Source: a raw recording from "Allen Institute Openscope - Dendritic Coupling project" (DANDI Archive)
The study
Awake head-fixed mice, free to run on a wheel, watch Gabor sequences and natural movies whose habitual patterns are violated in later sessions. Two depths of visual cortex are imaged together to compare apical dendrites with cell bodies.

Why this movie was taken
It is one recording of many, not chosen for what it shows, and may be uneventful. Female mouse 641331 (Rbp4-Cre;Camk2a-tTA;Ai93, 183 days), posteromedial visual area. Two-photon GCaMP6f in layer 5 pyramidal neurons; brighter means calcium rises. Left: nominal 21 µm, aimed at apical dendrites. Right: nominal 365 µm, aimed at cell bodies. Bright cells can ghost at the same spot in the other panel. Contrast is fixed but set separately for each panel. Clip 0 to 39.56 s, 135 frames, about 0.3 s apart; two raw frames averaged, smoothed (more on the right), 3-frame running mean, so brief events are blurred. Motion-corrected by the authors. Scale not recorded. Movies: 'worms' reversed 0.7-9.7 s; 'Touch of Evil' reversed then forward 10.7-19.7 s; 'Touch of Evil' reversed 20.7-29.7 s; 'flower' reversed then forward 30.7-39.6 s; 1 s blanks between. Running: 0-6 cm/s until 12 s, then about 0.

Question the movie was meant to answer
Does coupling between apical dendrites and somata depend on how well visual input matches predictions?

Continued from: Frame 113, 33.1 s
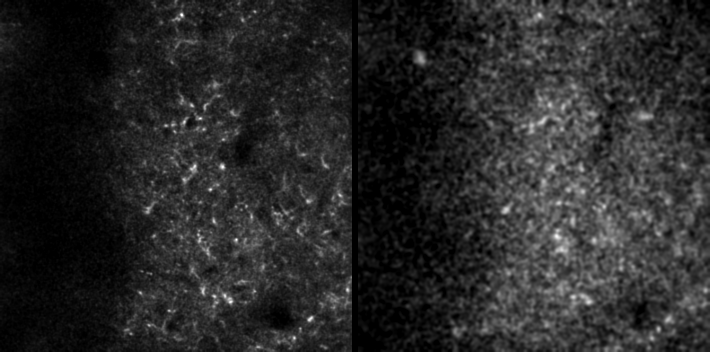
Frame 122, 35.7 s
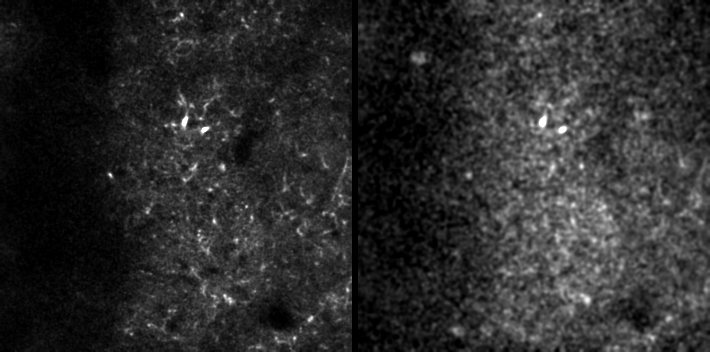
Layer 5 tufts pass through about 1 s of low activity, then produce a strong local bout in a few branches. One short segment in the lower middle brightens by 34.2 s, holds at 34.8 s and has faded by 35.1 s, and a pair of segments at the far edge lights from 34.5 to 35.1 s. Two compact segments flanking the small dark gap above the central vessel then rise steeply from 35.1 s and are brighter still at 35.7 s. A punctum at the flank's edge lights with them, so one tuft's dendritic spike or common input to several tufts could explain the timing. If this clip reverses direction midway, near 35.2 s, the onset is close to that switch, but averaging and a single occurrence leave it a weak candidate response. Inactive dendrites hold their pattern, making axial movement unlikely as the main cause.

The deep twins match in shape and timing, as ghosts would, so somatic firing beneath them cannot be read. The patch beside the central vessel brightens slightly at 34.5 to 35.1 s and then fades without a superficial twin. The change is close to noise, so it only hints at a soma clearing calcium.

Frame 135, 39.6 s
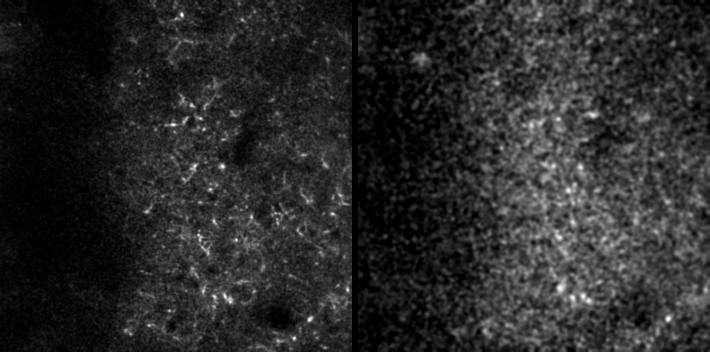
Layer 5 tufts hand activity from one small set of branches to the next, then quiet down as the clip ends. The punctum at the flank's edge is nearly lost by 36.3 s, while the pair around the small dark gap stays bright until then and has largely faded by 36.9 s; this weakens, without excluding, my grouping of all three as one tuft. A compact lower-middle segment lights by 36.0 s, rises again to peak at 36.9 to 37.5 s and clears by 38.1 to 38.4 s, suggesting a separate dendrite with two closely spaced bursts. A branch near the flank's lower end brightens by 38.4 s and fades by 39.6 s.

The sharp deep signals follow these branches, as ghosts would. The probable soma at the flank's lower edge shows no transient beyond its usual fluctuation, and the upper patch persists. Here only the tufts are clearly active. No tuft and soma can be assigned to one neuron, so this clip cannot test whether prediction changes their coupling.

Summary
Layer 5 pyramidal neurons combine feedforward drive, arriving largely near the soma, with contextual input to their tufts. In other work, back-propagating spikes plus tuft input trigger dendritic calcium spikes. Here the tufts took up calcium in brief bouts confined to small, changing sets of branches, against a stable background. A cluster near the lower vessel was engaged from 6.5 to 7.4 s and mostly cleared by 8.3 s. Distant branches brightened together at 23.3 to 23.9 s and gave way at 24.5 s to a second scattered group, which had also lit at 15.1 to 15.6 s. Other bouts crossed the blanks after 19.7 and 29.7 s, and no clip onset or offset evoked a plane-wide response. Deeper, a few diffuse patches, probably somata, rose and fell on their own schedules: most strongly beside the lower vessel, peaking at 3.8 and 7.4 s, then in the middle of the flank near 6.5 s and at its lower edge near 25.4 s. Dendritic spikes, bursts or shared input could explain the tuft bouts. Inactive dendrites kept their pattern throughout, so large axial movement is unlikely.

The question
This movie does not answer it. Superficial and deep signals often rose together, as at 7.4 s, but their matching shapes and positions point to ghosts rather than coupled compartments. The hooked deep signal rose at 8.0 s as the overlying dendrite faded, and the patches beside the lower vessel and at the flank's lower edge were bright without a superficial twin. These show genuine deep activity, but no tuft can be traced to its soma. An unmatched soma may have a tuft that is shadowed or out of plane; in primary visual cortex about 40% of somatic transients also weaken before reaching the distal tuft, and neither visual stimulation nor running changed the coupling (PMC6974354). Two clips contain a forward half, but each clip played once, with different images and with running stopping near 12 s. Coupling cannot be compared across levels of prediction.

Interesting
1. Some groups recurred. Two spots near the upper edge lit together near 2.4 and 4.4 s, a far-side row near 0 and 31.6 s, and at least five widely scattered sites at 15.1 to 15.6 and 24.5 to 25.7 s. Each may be one tuft crossing the section repeatedly, or several tufts sharing input. I am confident of the recurrence, not of its cause. Sparse labelling with volumetric reconstruction would decide.

2. Bouts differed in length. Most lasted no longer than the roughly 0.9 s that averaging gives a brief event, whereas the scattered group at 24.5 s declined over about 1.5 s and the fork tip showed two humps between 30.7 and 32.5 s. Stronger or repeated bursts could explain the longer ones. My confidence in the difference is moderate, in the mechanism low. Faster single-plane imaging, voltage imaging or local NMDA-receptor block could test this.

3. Three probable somata fired at separate times. The one beside the lower vessel had two transients about 3.6 s apart and then fell silent, and the one at the flank's lower edge had a clear burst only at 25.4 s, with a weaker rise near 19.5 s. It could be intermittent bursting. I am fairly sure of the strong events, less of the weak one. Longer recordings, simultaneous electrophysiology and repeated clips would separate spontaneous firing from visual responses.

